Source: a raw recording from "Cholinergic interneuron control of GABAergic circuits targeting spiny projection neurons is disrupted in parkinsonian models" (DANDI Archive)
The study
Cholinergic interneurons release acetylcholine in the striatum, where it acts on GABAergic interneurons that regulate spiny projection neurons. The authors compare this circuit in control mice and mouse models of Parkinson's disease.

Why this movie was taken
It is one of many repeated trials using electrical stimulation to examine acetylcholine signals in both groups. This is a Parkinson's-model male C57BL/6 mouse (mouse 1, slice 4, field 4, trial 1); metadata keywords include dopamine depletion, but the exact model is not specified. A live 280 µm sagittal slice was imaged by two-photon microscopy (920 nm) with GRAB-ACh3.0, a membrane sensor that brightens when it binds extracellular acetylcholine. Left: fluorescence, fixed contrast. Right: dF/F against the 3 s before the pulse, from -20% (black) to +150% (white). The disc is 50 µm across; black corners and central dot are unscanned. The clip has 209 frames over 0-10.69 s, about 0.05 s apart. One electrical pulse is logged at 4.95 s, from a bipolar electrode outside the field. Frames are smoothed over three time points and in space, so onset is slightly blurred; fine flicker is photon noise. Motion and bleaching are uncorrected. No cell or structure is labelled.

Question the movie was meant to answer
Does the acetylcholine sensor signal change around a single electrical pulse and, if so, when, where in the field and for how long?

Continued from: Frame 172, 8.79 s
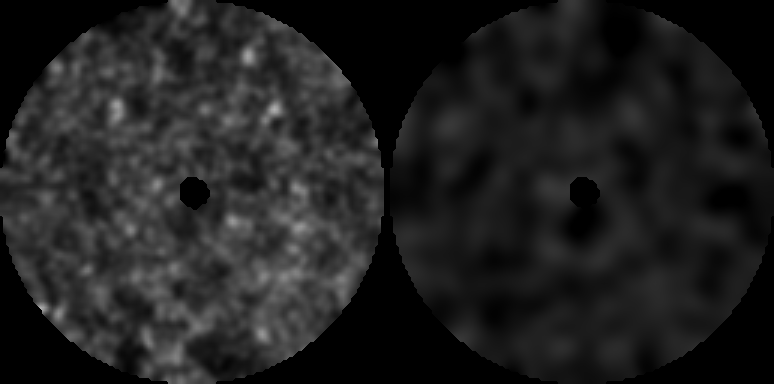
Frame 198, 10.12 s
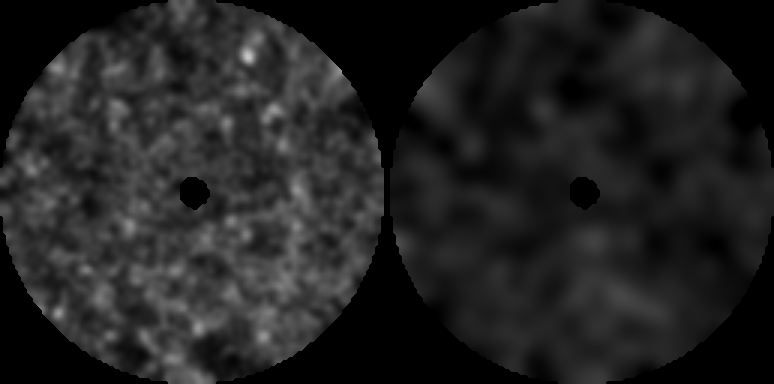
Acetylcholine signalling stays at rest in this neuropil from 8.79 to 10.12 s, more than five seconds after the pulse, with no second field-wide release or abrupt dip. Sensor dF/F averages about -3%, on the same slow, field-wide slide that mild bleaching would give. A faint patch between the centre and rim at 8.99 s is no longer distinct by 9.25 s, and those in the lower neuropil at 10.12 s are no stronger than the usual flicker.

The strongest local spot is a bright one bordering the unscanned centre at 9.76 s. It lasts only as long as one raw sample spread by the smoothing, whereas the evoked signal took several samples to fade, so edge noise is likelier than release. The dip beside the centre is gone at 8.99 s, and the dark patches there at 9.46 s differ in shape, which also fits noise.

The lasting return to rest fits one synchronised release burst that was cleared, probably by acetylcholinesterase and diffusion. Tonic acetylcholine and the effect of dopamine depletion cannot be read from this single trial without control slices.

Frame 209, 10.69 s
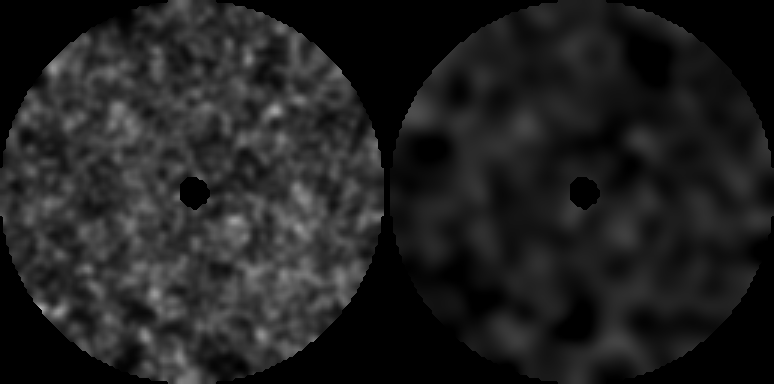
Acetylcholine signalling ends the recording at rest, 5.7 s after the pulse, with no second field-wide release, rebound or abrupt dip. Sensor dF/F averages about -3%, on the slow slide expected of mild bleaching. The stronger mottling at 10.69 s, including a dip where a bright grain near the rim had stood out until 10.59 s, appears without a shared shift. The last sample probably has fewer time points to smooth, so noise is likelier than local acetylcholine loss.

Across the movie, one pulse evoked one transient over essentially the whole 50 µm of neuropil. It peaked within about 0.1 s, halved by about 0.25 s and was under a tenth of its peak by about 0.65 s, leaving a small tail for a second or two more. This fits synchronised release from many cholinergic varicosities, then clearance by acetylcholinesterase and diffusion. The tissue or scan also slipped by about 0.85 µm at the pulse and crept back over some two seconds, so single bright or dark spots in that time are unreliable. These parkinsonian-model axons can still release acetylcholine when stimulated, but whether release or clearance is altered needs control slices and repeated trials.

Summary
Cholinergic interneurons supply this striatal neuropil with acetylcholine through dense axons, and acetylcholinesterase normally removes it quickly. In other work, the transmitter excites some GABAergic interneurons, which inhibit spiny projection neurons; this movie shows only the acetylcholine sensor.

From 0 to 4.83 s, GRAB-ACh3.0 stayed at rest with scattered flicker and a slow, bleaching-like slide of about five percentage points, so any spontaneous release was too sparse to resolve and tonic acetylcholine remained unmeasured. Around the pulse logged at 4.95 s, the sensor brightened across the neuropil, reaching about +85% dF/F on average at 4.99-5.04 s. Many varicosities probably released together, driven directly or partly by glutamatergic inputs.

The signal then fell throughout the patch, to about half its peak by 5.19 s, under a third by 5.29 s and under a tenth by 5.60 s. Acetylcholinesterase and diffusion probably cleared the transmitter, while sensor unbinding shaped the visible decay. A tail of a few percent faded over the next second or two, and the neuropil then stayed at rest until 10.69 s.

The tissue or scan also jumped by about 0.85 µm with the pulse and crept back over some two seconds. This does not change the field average, but it creates false bright and dark spots, especially at the lower rim.

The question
Yes: a single pulse is followed by one clear rise in the acetylcholine sensor. The movie answers this clearly for this trial. The field is at rest at 4.83 s, begins brightening at 4.88 s and responds across essentially the whole disc by 4.99 s. The apparent start before the logged pulse is explained by three-point smoothing, so exact onset is uncertain by roughly one sample. The peak comes within about 0.1 s, half-decay by about 5.19 s and most of the signal is gone by 5.60 s, with a weak tail after it.

No release site can be localised. The early centre-to-rim difference is very probably scan order: allowing for smoothing, the rim rises as high as the centre one sample later, and control and other parkinsonian-model clips show the same lead. The movie does not show whether dopamine depletion changes the response; two control clips peaked near +70-75%, within the roughly +60-90% seen across four parkinsonian-model clips including this one.

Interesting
1. Neuropil-wide but patchy response. The whole neuropil brightens and dims together, suggesting overlapping release from many varicosities. Within it, a pattern of stronger and weaker patches outlasts the smoothing and remains after the slip is allowed for, so local varicosity or sensor density probably varies. Confidence is high for the shared rise and moderate for the pattern. Motion-corrected repeats with labelled cholinergic axons, weaker pulses and tetrodotoxin would test this.

2. Fast decay. The signal falls with a time constant near 0.2 s, so acetylcholine leaves the sensor quickly. The decay itself is fairly certain, but whether breakdown or unbinding sets its pace here is unknown. In other striatal slices, inhibiting acetylcholinesterase prolonged this sensor's signal (PMC13449880), so breakdown probably matters; partial inhibition in this tissue and calibrated brief acetylcholine puffs would separate the two.

3. No visible after-response. No second release or abrupt field-wide dip follows; the final few percent below baseline continue the slow slide seen before the pulse. The pulse apparently triggers no large rebound, and a cholinergic pause is neither shown nor excluded. Confidence is moderate for large events and low for small ones. Averaged trials with cell-attached recordings could reveal a pause. Paired pulses could test release depression, though broad muscarinic antagonists would also block this muscarinic-based sensor.

